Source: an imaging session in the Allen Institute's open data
# Somatostatin cells that need a scene, and a shallow minority that a scene shuts down

Seventy minutes into this recording, a grey screen gave way to a film, and the labelled inhibitory cells of a mouse's visual cortex traded places. Twenty-six cells that had been nearly silent became more active than they had been during an hour of a visual task. Eleven others had supplied most of the activity on the grey screen, and most of them fell quiet. One had fired with every bout of running. The mouse went on running, and the cell no longer followed.

All 37 cells carried the same genetic label, for somatostatin (Sst). The majority behave as Sst cells are expected to, although the task drew on only a small part of their range. The minority lie almost all close to the cortical surface, and several behave more like the cell class that usually opposes them.

## The circuit and the experiment

Other work has established that Sst cells gather excitation from nearby pyramidal neurons and return inhibition, largely to their dendrites. Their excitatory inputs facilitate, growing stronger with repeated use, so their inhibition arrives with a delay (Stachniak et al., 2023). Sst cells and a second inhibitory class, the VIP cells, inhibit each other. Sst cells favour high-contrast stimuli, which suppress many VIP cells (Millman et al., 2020).

Here, two-photon imaging followed the calcium indicator GCaMP6f about 11 times a second in a seven-month-old female mouse. Twenty-five cells lay in primary visual cortex (V1), at depths of 75, 150 and 225 µm. Twelve lay in the neighbouring lateromedial area (LM), at 225 and 300 µm, so every shallow cell was in V1. Signal sizes below are percentage rises above resting brightness, an indirect measure of firing.

The mouse watched one of eight natural pictures flash for 250 ms every 750 ms, and earned water by licking when the picture changed. About one flash in 27 was omitted. This was only her third session with these pictures, after training on another set. Five minutes of grey screen preceded and followed the hour-long task, and ten showings of a 30-second film ended the session.

For 45 minutes she caught 74 of 86 changes, typically licking at 0.38 s, but she often licked early and also licked on 6 of 11 sham changes. In the last 15 minutes she caught only 3 of 86.

## One label covers opposite responses to a film

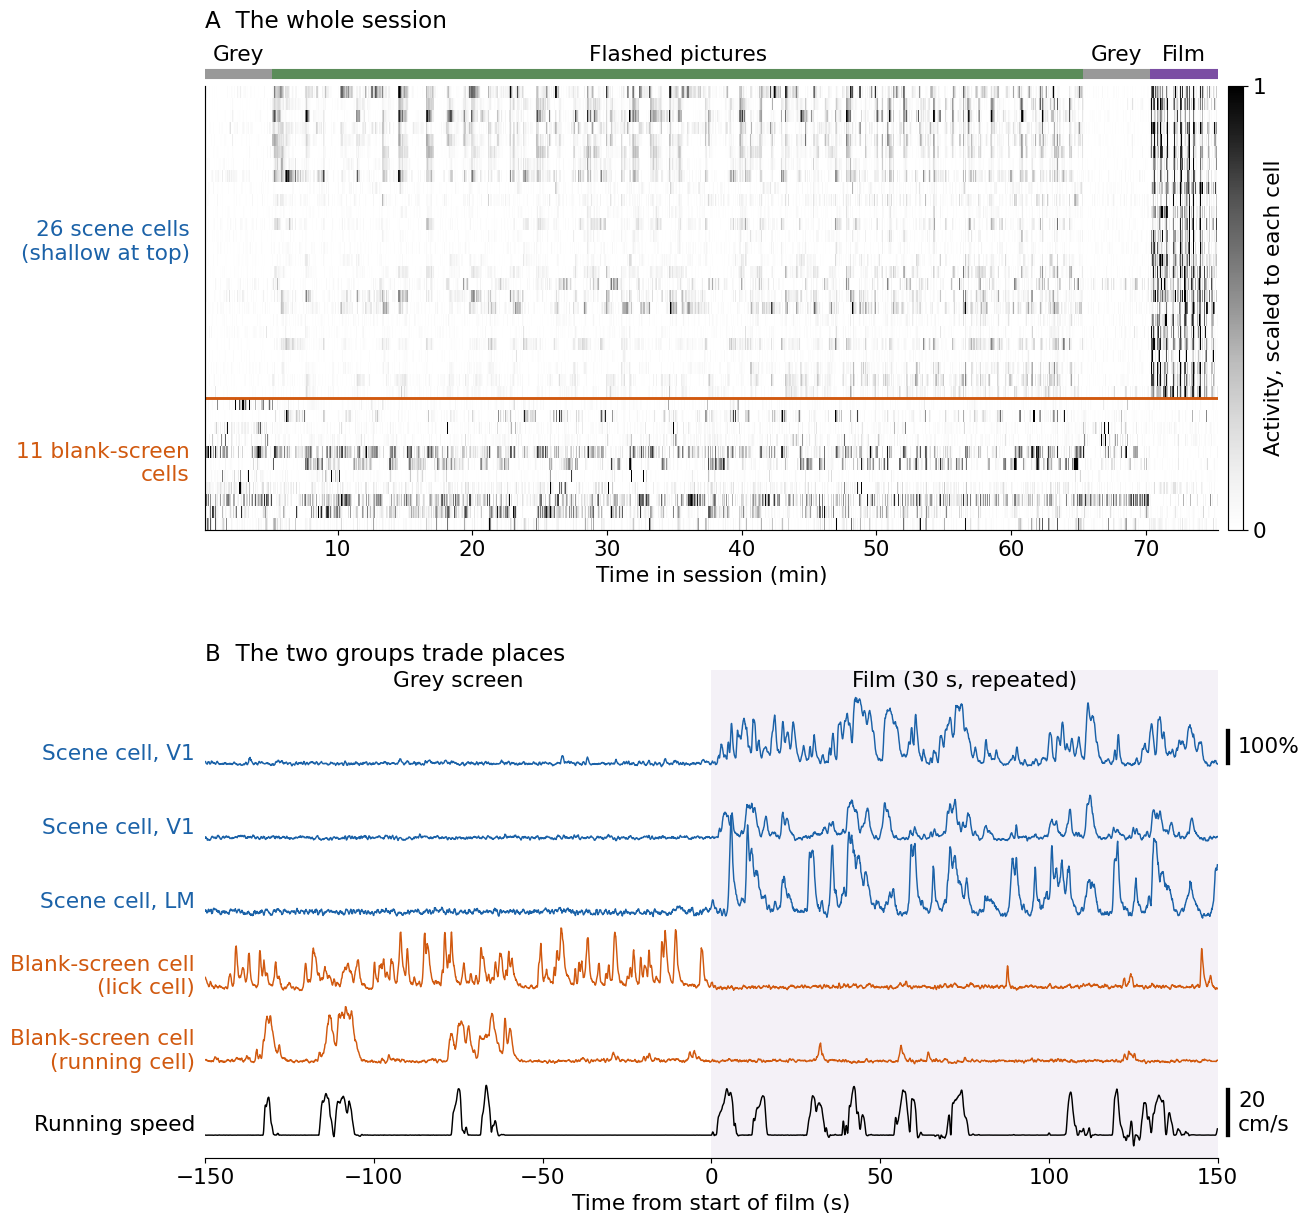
The film divided the cells with a clear gap. In 26, called scene cells here, the mean signal rose by at least 7 percentage points over the preceding grey screen. In the other 11, the blank-screen cells, it fell clearly in six and changed by about one point or less in five. Odd and even showings gave the same division.

The groups also differed on the opening grey screen, more than an hour earlier. There, 17 of the 26 scene cells produced no detectable calcium transient in five minutes, while the median blank-screen cell produced 5.0 per minute. During the film the median scene cell produced about 12 per minute and the median blank-screen cell 0.4.

Blank-screen cells made up 10 of the 18 cells at 75–150 µm, but only 1 of the 19 deeper cells, and none of the seven at 225 µm in V1. Clearer imaging near the surface does not explain the difference between the groups. Within the shallow planes, scene cells produced a median 0.2 transients per minute on grey, against 5.3 for their neighbours. However, cells are found by their activity, so a cell that ignored the film had to be active at some other time to be counted. The proportions are no census.

The scene cells probably depend on strong pyramidal input to fire at all, whereas the blank-screen cells have another source of drive. The minority is a mixture rather than one type. Two members supplied two-thirds of its signal on the closing grey screen. Two others were strongly driven by particular pictures, one of them also by a single moment of the film, and another was rarely active at any time.

## The task barely recruits the deeper scene cells

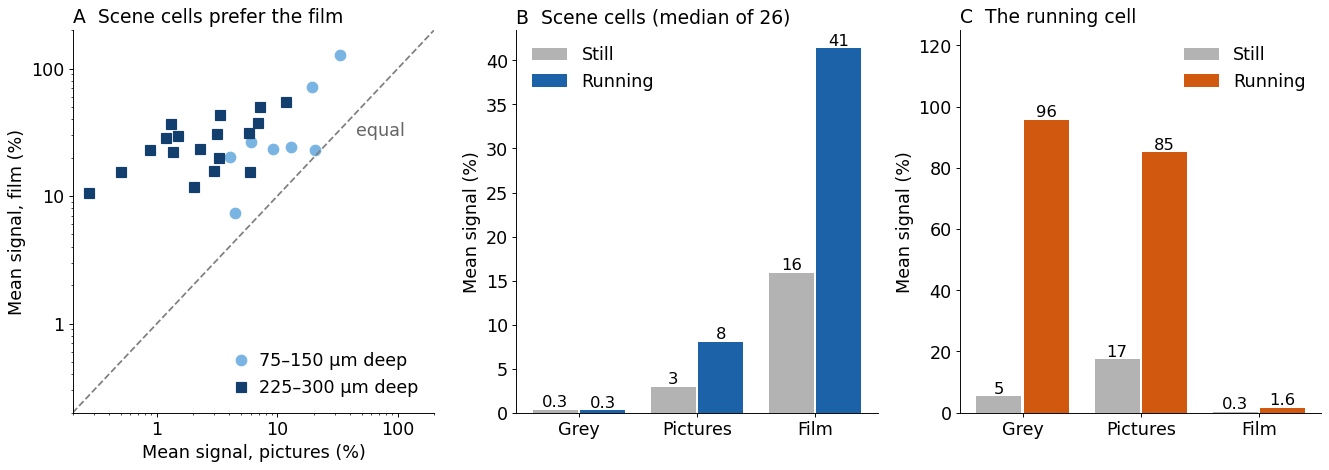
Every scene cell responded to the flashes, peaking a median 0.29 s after onset. Yet the median cell's average signal was 3.7% during the task and 24% during the film. Cell by cell, the film gave a median 5.6 times as much activity. The gaps between flashes are not the whole reason, because the peaks differed too. The best moment of the film raised the median cell by 98%, and the best picture by 17%.

The advantage was threefold in the eight shallow scene cells and tenfold in the 18 deeper ones (panel A), but drift probably inflates that contrast. Over the hour the deeper cells came to stand out twice as brightly from their surroundings, as if moving into focus, and their task signal tripled. Against the task's last ten minutes, the advantage was 4.4 times overall, 2.5 in the shallow cells and 6 in the deeper ones.

Arousal explains another part. The mouse ran for 28% of the film and only 5% of the task. With the mouse still and her pupil at a similar size, the advantage shrank to between 2.4 and 3.7 times, depending on how moments were matched. It nearly vanished in the shallow cells (1.0 to 1.3 times) and survived in the deeper ones (3.5 to 4.3 times).

One plausible mechanism is that a continuous, moving scene keeps pyramidal cells firing long enough for their synapses onto Sst cells to facilitate, while a quarter-second flash does not. Familiarity may add to this. Sst cells in V1 respond more to familiar than to novel stimuli (Hayden et al., 2021), and these pictures were still fairly new. This session cannot separate motion, contrast, duration and familiarity. It does show that cells which look feeble in the task can be highly responsive.

## The screen decides which cells follow running

Running did almost nothing to the typical scene cell on the closing grey screen, where its signal was 0.3% whether the mouse ran or sat (panel B). Only three of the 26 rose reliably. During the film, running roughly doubled the response to the same moment of footage (median 2.1 times), and 25 of 26 cells increased. None of 1,000 reshufflings of the running record among the showings gave so large an effect. Responses more than halved over the ten showings while running also waned, and allowing for that trend left a gain of 1.6. Running speed was about 12 cm/s in both settings, with a similarly wide pupil.

Locomotion, or the arousal that comes with it, therefore seems to amplify a visual input to these cells and supply little drive of its own. This resembles the finding that running excites Sst cells during visual stimulation but has little effect in darkness (Pakan et al., 2016). On a grey screen, however, other work found that running excites most Sst cells (Dipoppa et al., 2018), which the six short bouts here did not show.

One blank-screen cell in V1 followed the opposite rule (panel C). On grey, its signal rose from 5% at rest to 96% during running, and it responded in all six bouts. Among the flashed pictures, running took it to 85%. During the film, across 16 bouts, it reached only 1.6%. It still gave occasional transients, so it had not slipped out of focus. The single blank-screen cell in LM did the same on a smaller scale, with 32% during running on grey and 5% during running in the film.

Continuous vision can thus veto a strong movement signal. Visually driven inhibition is the probable cause, and the half-second gaps between pictures seem long enough to let the cell escape it.

## Scene cells respond more to the second flash than the first

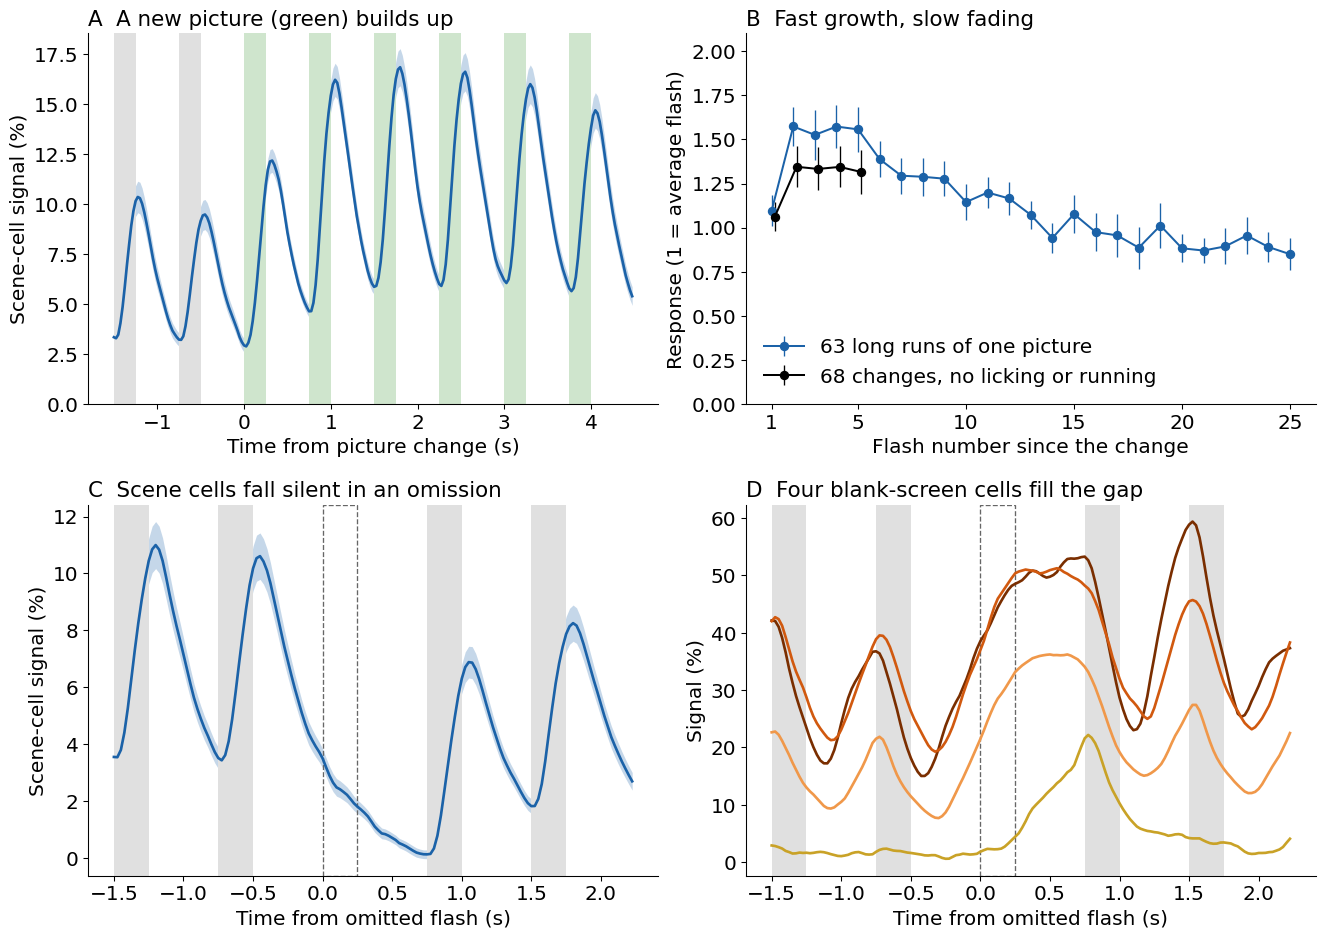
The first flash of a new picture is the one that earns the reward. On average it drove scene cells about 40% harder than the last flash of the old picture, but the second flash evoked a response 39% larger again (95% interval 29–51%), after allowing for calcium left over from the first. This second increase appeared in 23 of 26 cells and for all eight pictures. It was 54% after rewarded changes, when the pupil also widened. It was still 25–30% after changes with no licking, no running and a steady pupil.

The response stayed high until about the fifth flash and then faded. In long runs of one picture it had lost 42% by flashes 21–25, some 15 to 18 seconds after the change. Falling arousal accompanied this decline but did not account for all of it.

Two further observations suggest that recent drive helps the next response. First, omitting a flash gave the cells a longer rest, yet the following response was 27% smaller, again allowing for leftover calcium. Second, the previous picture mattered. When one of a cell's favourite pictures followed another that drove it well, the first response reached 85% of its usual size. After a picture that drove it poorly, it reached only 49%. Nearly every cell showed this difference. Fatigue would predict the opposite in both cases.

These results fit facilitating inputs, or some other excitability that lingers for about a second, on top of slower adaptation. If so, Sst inhibition is strongest about one to three seconds after a new stimulus arrives. One rival remains open. The indicator responds disproportionately when calcium is already raised, which could mimic part of the growth, and the labelled tissue around the cells gained only about 10%. Electrical recordings would be needed to settle it.

## Some blank-screen cells fill the gaps in vision

Six of the 11 blank-screen cells ran in counterphase to the flashes, falling while the picture was on and climbing in the gap. When a flash was omitted, the scene cells sank toward baseline and none showed a response (panel C). Five blank-screen cells instead rose above their usual level. In four, all in shallow V1, the rise also occurred without licking or running. Averaged over all omissions (panel D), three of these climbed to 1.3 to 1.8 times their peak in an ordinary gap. The fourth was almost silent in ordinary gaps and reached about 20%, through large responses to roughly one omission in six.

This need not be a prediction of the missing picture. The same cells were active during minutes of plain grey, when no flash was due, which points to release from suppression. That may not be the whole account, since three were more active in omissions than on steady grey, even with the mouse still. The film also suggests release. One of these cells dropped from 44% in the last half-minute of grey to baseline when the film began. It reappeared in the film's lulls, mainly in the last six showings, averaging 13% in the fifth of the film when scene cells were least active and about zero otherwise.

It is tempting to conclude that scene cells inhibit blank-screen cells, but the evidence is mixed. Trial-to-trial fluctuations in the two groups were essentially unrelated (mean correlation 0.03), where strong direct inhibition might have made them negative. Nor did the pictures that best drove scene cells consistently suppress the others most. Both groups could simply receive opposite effects from the same stimulus.

Ramping between flashes and through omissions is the known signature of VIP cells viewing familiar pictures in this task (Garrett et al., 2020). Finding it under an Sst label is the surprise of this session. The cells might be an unusual Sst subtype, since Sst subtypes do differ in how they follow brain state (Bugeon et al., 2022). They might also be mislabelled. This mouse line marks some parvalbumin cells, though only about 3% of labelled cells in upper V1 (Hu et al., 2013). Activity alone cannot establish their identity.

## Eighteen cells identify the picture three times in four

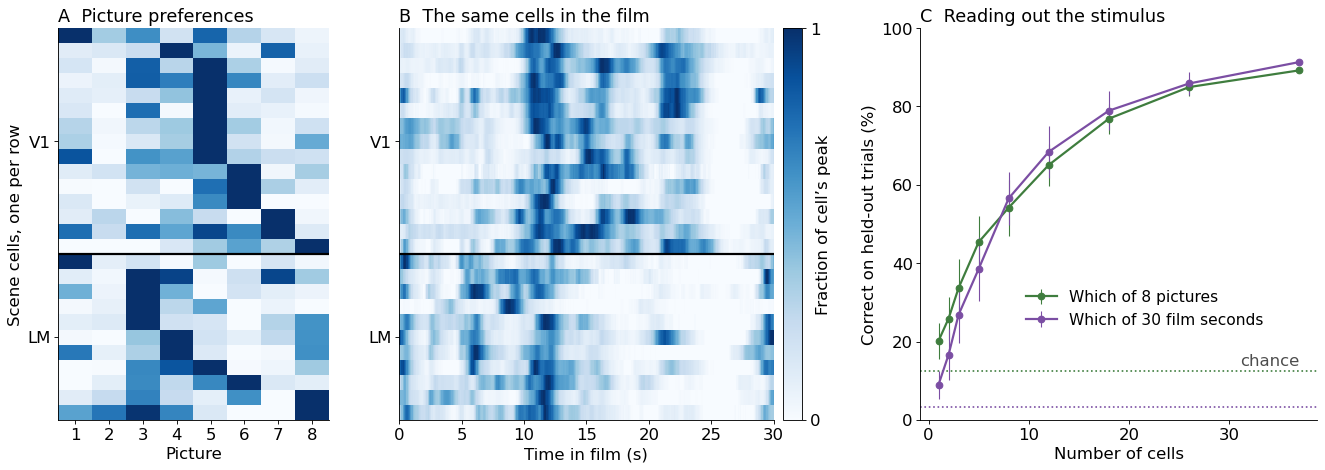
Scene cells were far from uniform. All 26 distinguished among the pictures, and the median cell exceeded half its maximum for only two of the eight. They also repeated their film responses closely, with a median correlation of 0.74 between single showings. Half peaked in the same passage, 10 to 13 seconds in, and the population fell to baseline at 25 to 28 seconds.

On held-out flashes, one randomly chosen cell identified the picture 20% of the time, against a chance level of 12.5%. Eight cells reached 54%, eighteen 77% and all 37 reached 89%. The same numbers of cells identified the current second of the film 9%, 57%, 79% and 91% of the time, against a chance level of 3.3%. The mouse's movements, pupil and gaze alone gave only 10% for pictures and 7% for the film. The labelled tissue around the cells also identified the picture (83%), but removing its contribution entirely left the cells at 89%.

Accuracy was 54% on the first flash of a new picture and 90% on the second, but much of that dip belongs to the slow calcium signal: most first-flash errors named the old picture. Discounting leftover calcium gave 73% against 88%, leaving the first flash nearly as informative as the adapted ones late in a run. Giving up on the task made little difference: over the first ten flashes of each picture, accuracy was 93% while she worked and 90% afterwards.

Cells at different depths in one area had moderately similar picture preferences (correlation 0.36), while V1 and LM cells had little in common (0.08). Each cell probably inherits its preferences from the pyramidal cells around it. The two imaged patches may simply have viewed different parts of the screen.

## The best single reporters of behaviour are two blank-screen cells

The picture code was spread over many cells, but two cells, the best of the 37, reported actions well. During the task, the running cell alone correctly ranked a running moment above a still one in 91% of comparisons, where chance is 50%. All 26 scene cells together managed 90%. During the film the running cell fell to chance.

The cell that surfaced in the film's lulls also marked the start of licking. Its signal rose from 14% to 75%, peaking a quarter of a second after the first lick of a bout. It responded nearly as strongly to unrewarded licks as to rewarded ones, and also to licks on the opening grey screen. The surrounding tissue brightened only an eighth as much. This cell alone separated flashes with and without a lick in 84% of comparisons, against 72% for all scene cells and 90% for the whole population. Yet it was also highly active on the closing grey screen, when the mouse never licked. Its outline is compact enough that it could be a thick dendrite.

These signals accompany actions and barely foretell them. Around flash onset, before the lick, the whole population reached only 58%. A reasonable guess is that these shallow cells receive the movement-related and neuromodulatory inputs that arrive near the cortical surface.

## Driven scene cells fluctuate together

Scene cells shared their fluctuations around the average response during the pictures (mean correlation 0.12), and more so during the film (0.33). Allowing for running, pupil size and the fading over showings reduced the film value to 0.20. Pairs that fluctuated together in the task tended to do so in the film, where the two patterns of pairing correlated at 0.50. Common inputs, scaled by arousal, are the probable cause.

On the grey screen the mean correlation was only 0.04, but about four-fifths of the variation in these quiet cells was measurement noise. The grey-screen pattern of pairing resembled the evoked ones faintly (0.19 and 0.17), yet the two grey periods resembled each other no better (about 0.1). Isolated spikes may escape the indicator, so whether the same partnerships persist at rest remains open.

## What this suggests

In this one mouse, the main Sst population supplied a signal that was selective for the scene, built up over the first second of a new picture, faded with repetition and was amplified by running. A small, mixed, shallow population was active when the screen emptied, and two of its members carried the clearest single-cell signals of the animal's own movements. If both groups inhibit their neighbours, then the source of inhibition in upper visual cortex changes with what is on the screen. That is a guess, because neither their targets nor their molecular identities were recorded. What the session does show is that an average over these Sst-labelled cells would blend opposite behaviours.

